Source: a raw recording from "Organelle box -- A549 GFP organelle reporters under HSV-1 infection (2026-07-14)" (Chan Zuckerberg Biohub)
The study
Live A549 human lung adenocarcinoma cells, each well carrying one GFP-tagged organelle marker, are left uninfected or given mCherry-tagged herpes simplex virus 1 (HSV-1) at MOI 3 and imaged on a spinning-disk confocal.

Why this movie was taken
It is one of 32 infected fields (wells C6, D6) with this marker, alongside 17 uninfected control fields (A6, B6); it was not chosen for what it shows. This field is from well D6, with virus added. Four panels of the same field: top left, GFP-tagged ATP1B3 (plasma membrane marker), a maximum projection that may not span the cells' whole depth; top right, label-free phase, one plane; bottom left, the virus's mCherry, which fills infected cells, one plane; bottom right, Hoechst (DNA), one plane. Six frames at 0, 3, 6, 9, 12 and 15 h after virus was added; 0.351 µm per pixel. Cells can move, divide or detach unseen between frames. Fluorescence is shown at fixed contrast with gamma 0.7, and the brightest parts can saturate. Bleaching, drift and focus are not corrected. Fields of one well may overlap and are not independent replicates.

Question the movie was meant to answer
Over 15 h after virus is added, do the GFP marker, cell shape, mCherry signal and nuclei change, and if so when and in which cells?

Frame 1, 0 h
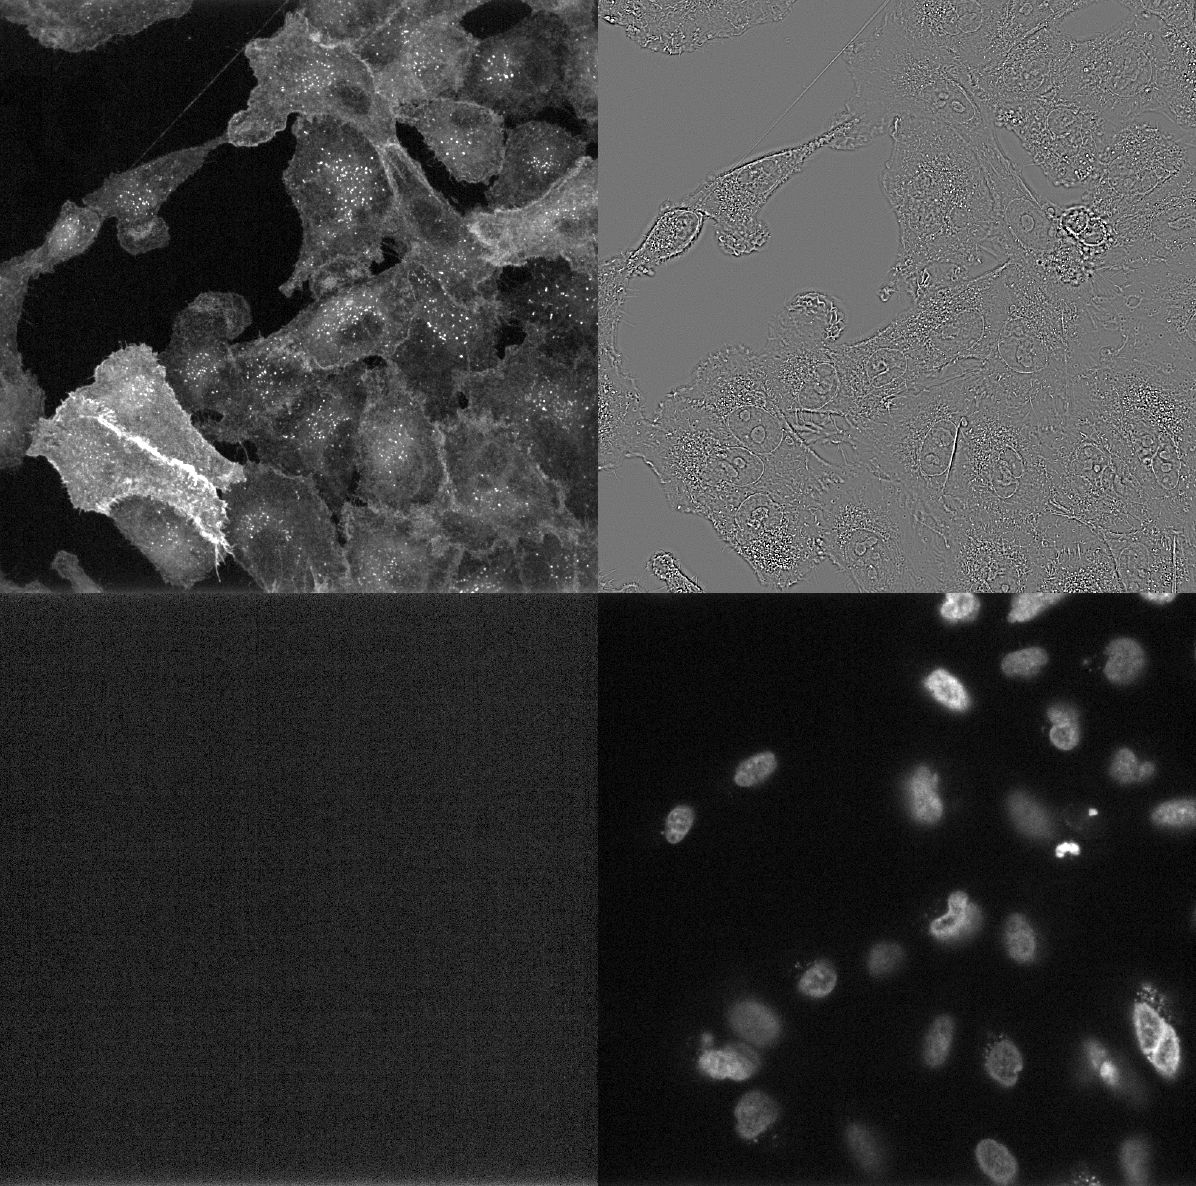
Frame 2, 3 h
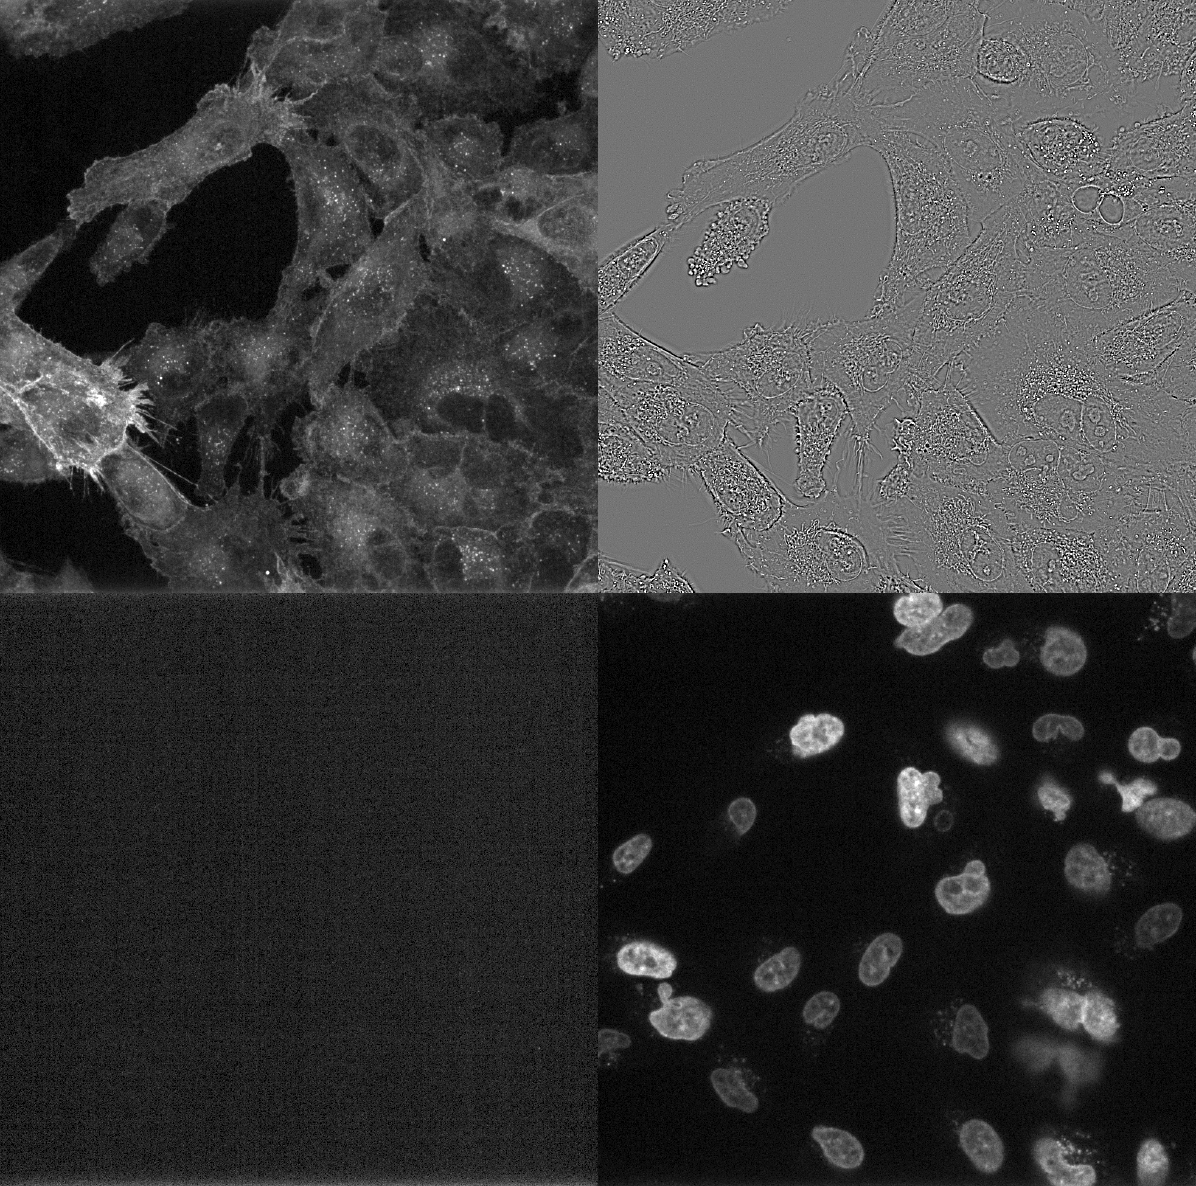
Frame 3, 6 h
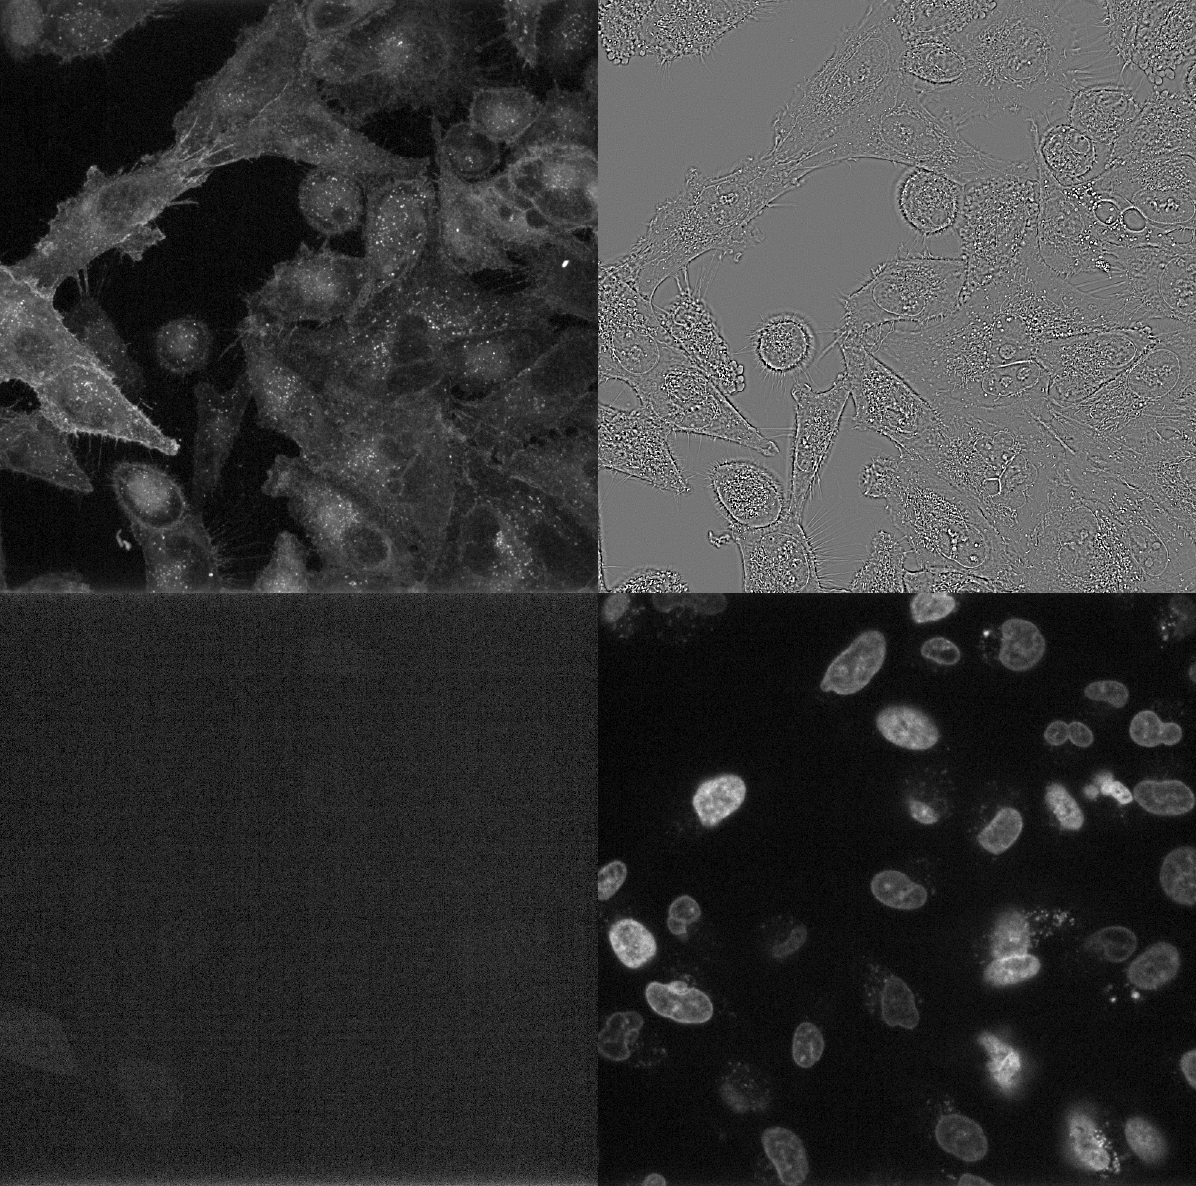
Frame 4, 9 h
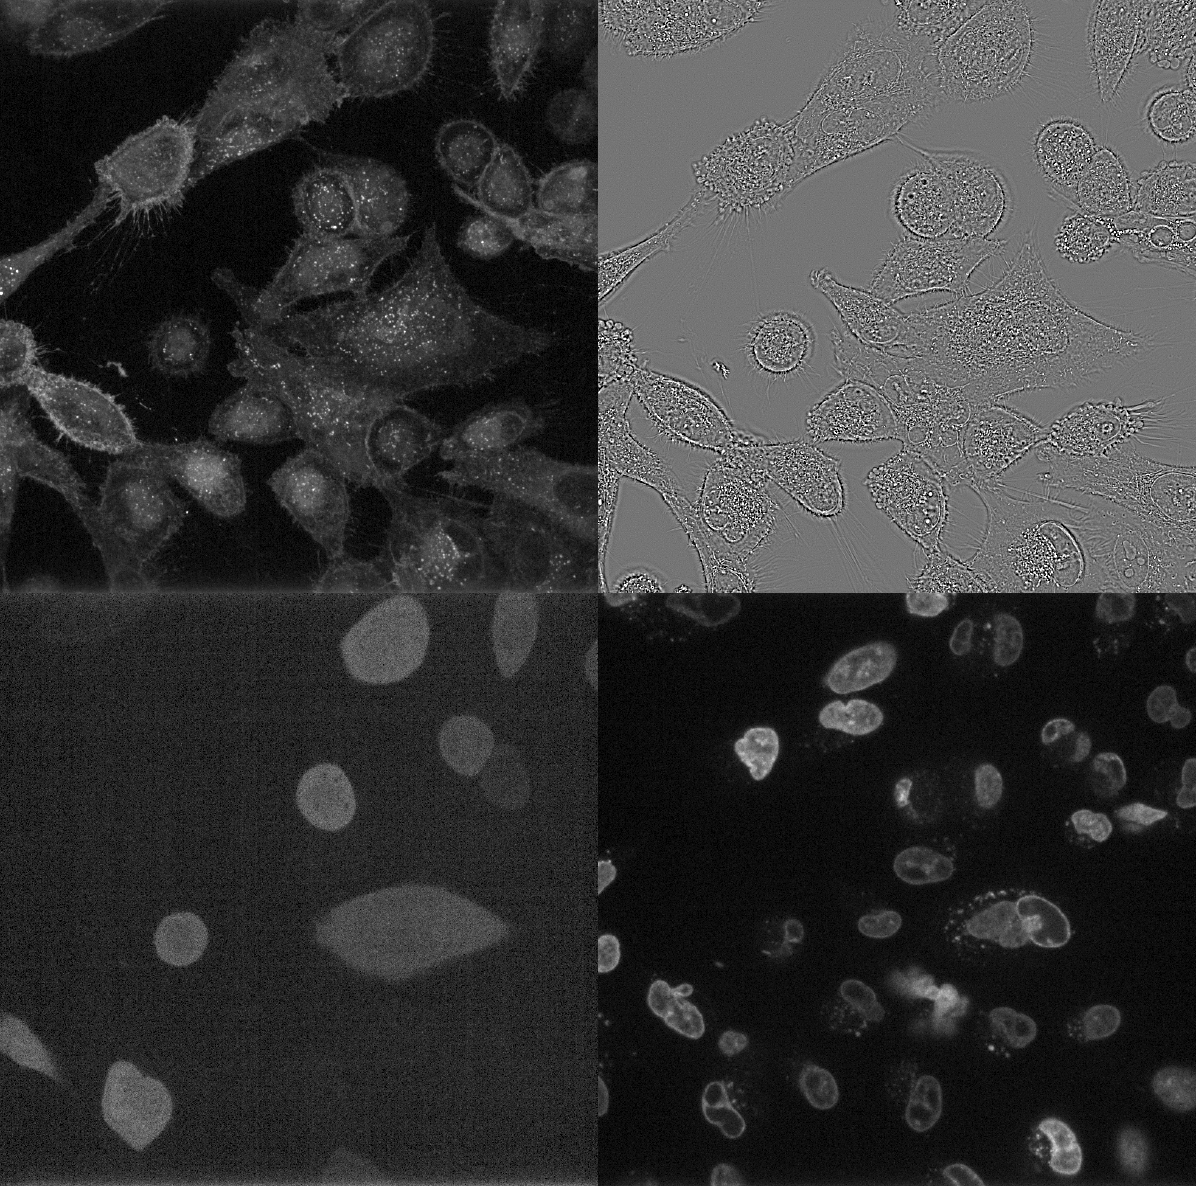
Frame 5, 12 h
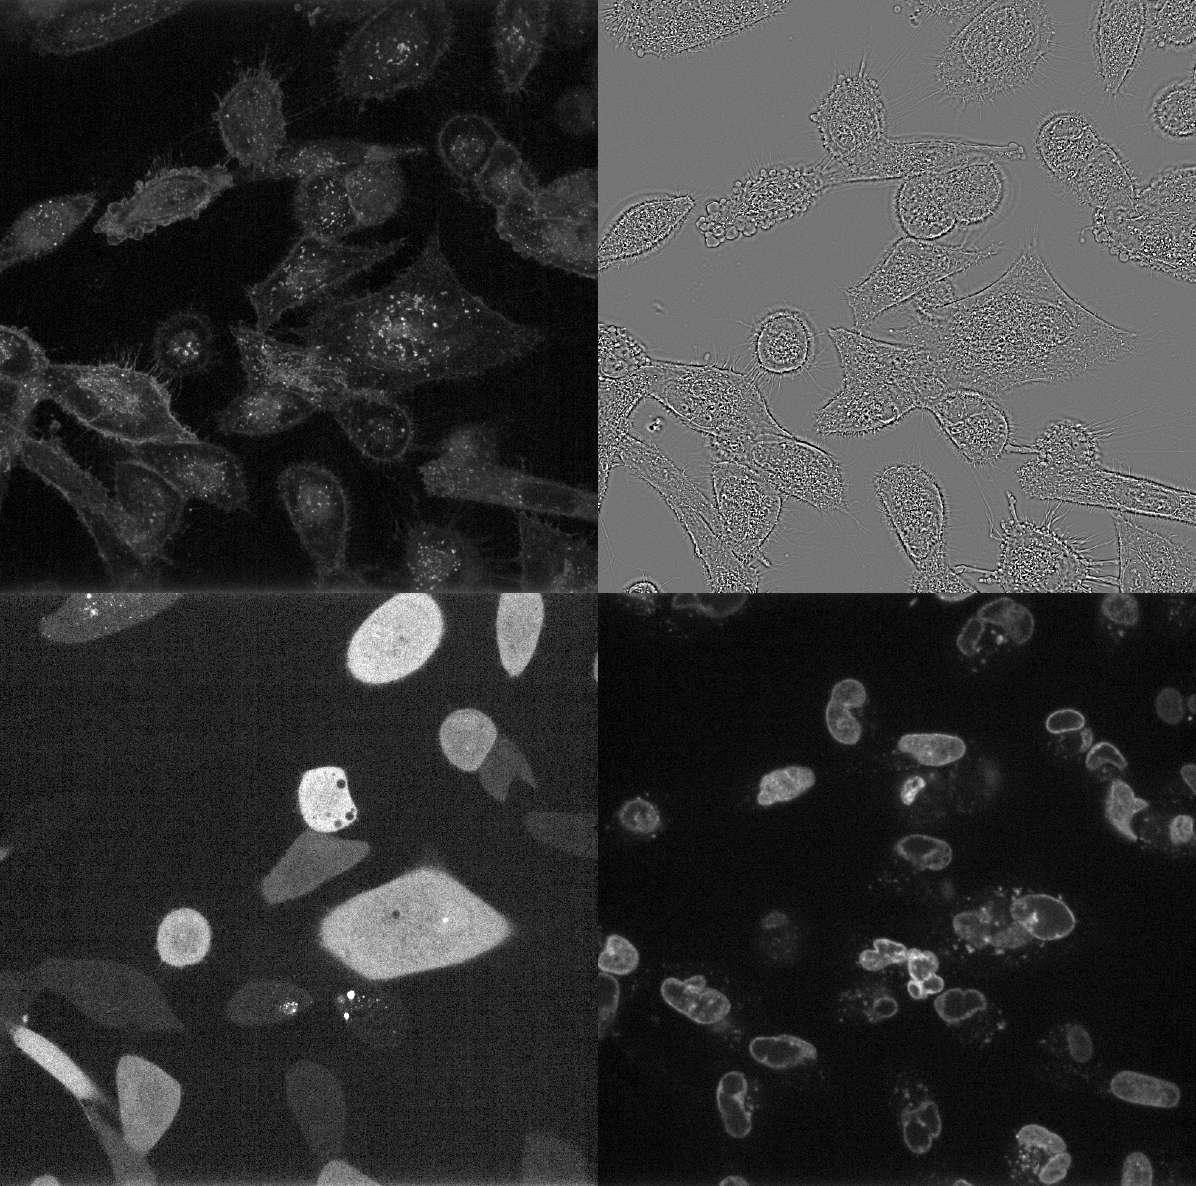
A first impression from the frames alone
The tagged Na+/K+-ATPase subunit is lost before any reporter appears, and in reporter-dark cells too. Seen: ATP1B3 signal over the cells is already lower at 3 h, when no cell shows mCherry, and dims at every later time until edges are faint at 15 h. My earlier comparison put it at about three quarters of the 0 h level at 3 h and one quarter at 15 h, while three control fields kept about three quarters or more. Known: HSV-1 vhs degrades host mRNA, and viral proteins can strip membrane proteins. Inference: shutoff alone would give a large loss by 3 h only if the tagged subunit turns over fast, so active removal, a pre-expression effect of incoming particles, or a factor in the inoculum are all open. Loss of a pump subunit could also affect cell volume and, because β subunits contribute to intercellular contacts, adhesion. The fusion protein may be less stable than native ATP1B3.

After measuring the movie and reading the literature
Tagged pump subunit fades before viral reporter appears
In 4 of 4 fields of lung cells given herpes simplex virus, the fluorescence of a tagged sodium-pump subunit fell by 15-26% within 3 hours, before the virus's red reporter could be seen, and by about four fifths by 15 hours, while 3 of 3 uninfected fields kept their total; the cause is untested.

The cause of this loss is untested: the dataset has no mock inoculum, vhs-null virus or decay curve for the tag. What is seen is a reproducible fall in fluorescence. GFP on ATP1B3, the beta3 subunit of the sodium-potassium pump, fell by 3 h in 4 of 4 infected fields from two wells, to 0.74-0.85 of the starting field total, and to 0.17-0.18 by 15 h; 3 of 3 control fields kept 0.91-1.16.

The first reader's control comparison needs correcting. Control cells also dim per area, to as little as 0.66 at 15 h, because they spread and crowd while the total holds. Around nuclei, normalised to controls, infected loss is 15-23% at 3 h and about 70% at 15 h.

The fall precedes the visible reporter: 0 of 150 segmented nuclei were mCherry-positive at 3 h. At 9 h the 102 dark nuclei had lost much of their GFP, though slightly less than positive ones in all four fields. At 15 h, 140 of 140 nuclei in three fields were at or below 0.53 of the starting median; the fourth had bright outliers. This is a population comparison, as cells were not followed from 0 h. It does not show loss in uninfected cells: dark means not yet detectable. Yet 39 of 173 nuclei stayed dark at 15 h, more than ideal MOI 3 predicts, so an inoculum or bystander effect remains possible.

Could the imaging do it? Cell area was unchanged or larger at 3 h, so rounding beyond the projected depth does not explain the early drop; later it could add to it. Retraction inflates late field totals but not the nuclear rings. Bleaching common to all wells is excluded by the controls; GFP quenching and a well-specific baseline are not.

Early host shutoff is the most economical cause. Virion vhs destroys 26% of host mRNA per hour by 2 h (PMC7925104), and tag half-lives of 5-7 h would then describe the curves. But this model did not beat simple exponential decay in three of four fields, and the main field's first step is too fast for it. Active removal could fill the gap, but the puncta share does not rise early. Tracked cells gave no consistent link between GFP loss and later mCherry.

The nearest paper opened is PMC3838292, vhs-dependent loss of tetherin. What remains new is a live time course for tagged ATP1B3 that begins before the reporter. Proteomic tables I could not open may already list ATP1B3. Pump function, native protein and adhesion were not measured.

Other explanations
1. Active viral removal (pUL56/GOPC-type trafficking change or endocytosis), alone or with shutoff: ~20%. For: the 3 h loss is fast for mRNA decay in the main field; bright bodies appear at 12-15 h. Against: puncta share does not rise early (0.04-0.07 of signal at 6-9 h, within the control range). Small rise at 12-15 h in some fields only.
2. Inoculum or medium effect not needing viral genes: ~12%. For: starts in the whole population by 3 h and includes cells still dark at 15 h; mock inoculum for controls is not stated. Against: the decline runs for 15 h alongside reporter and chromatin margination. It cannot be excluded, least of all for the 3 h step.
3. Bystander loss in truly uninfected neighbours: ~8%. For: the 23% dark nuclei at 15 h. Against: dark means below detection; the reporter cannot identify uninfected cells.
4. Imaging (projection depth, focus, well-specific 0 h baseline, bleaching, pH quenching of GFP): ~7%. Against: control totals are flat at the same contrast; area is unchanged or larger at 3 h (0.74 to 0.77, 0.63 to 0.63, 0.79 to 0.85, 0.76 to 0.76), so rounding out of the stack does not explain the 3 h drop. Later, when cells round up, a projection that misses their tops could add to the apparent loss.
5. Retraction and cell loss: ~3% as main cause. They inflate late whole-field loss (area 0.74 to 0.35 in main) but not the 3 h loss or per-nucleus values.

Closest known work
NEAREST OPENED: PMC3838292 (passages): HSV-1 depletes the membrane protein tetherin through vhs in HeLa, protein 1.2-fold down at 8 h and 3.4-fold at 16 h, largely spared in vhs-null. Same: host membrane protein lost, with a shutoff cause. Differs: tetherin, blots and fixed cells, slower. Left as new: a live time course for tagged ATP1B3 starting by 3 h and before the reporter, without the causal test that paper has.
PMC7925104 (passages): vhs mRNA loss 26% per hour by 2 h, ~30% to 8 h, fibroblasts. Same timing; differs: RNA, and no ATP1B3 in the passages returned.
PMC7539533 (passages): temporal proteome, and plasma-membrane profiling at 6 h, MOI 10, HaCaT; host proteins fall, some through pUL56. Table S6 (>700 proteins) could not be opened, so ATP1B3 may already be listed.
PMC13644772 (passages): pUL56 strips neuronal ion channels; no ATP1A/ATP1B text match; tables not accessible.
PMC7273502 (word search): HSV-1/VZV proteome, no ATP1B or ATPase match.
PMC8283768 (passages): beta1 degraded under high CO2 in alveolar cells; regulated beta loss is possible, but other stimulus and isoform.
PMC6070287 (abstract only): early translation shutoff in single HSV-infected cells; not a pump subunit.

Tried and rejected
Per-area mean alone: rejected, because controls fall too (0.66-0.85 at 15 h, threshold 26). Pixel mCherry classes: 11-22% of infected 0 h foreground is called positive by noise, so nuclei were used. Tracking 6-15 h (13-19 cells per field): GFP at 6 h v mCherry at 15 h rho -0.57, -0.23, -0.05, -0.63 (p 0.04, 0.42, 0.85, 0.004); GFP at 9 h v mCherry at 12 h 0.31, -0.43, -0.26, -0.50 (p 0.3, 0.11, 0.35, 0.03); fractional loss v mCherry 0.18, 0.05, 0.19, 0.48 (p 0.57, 0.85, 0.49, 0.04). So no consistent link in tracked cells, though dimmer cells tended to become redder in two fields, which counts somewhat against a loss wholly independent of infection progress. Links by nearest position were not checked by eye. Puncta share as early internalisation: no early difference. Shutoff model: did not win over simple exponential decay. Cells known to be uninfected within infected wells: not identifiable.

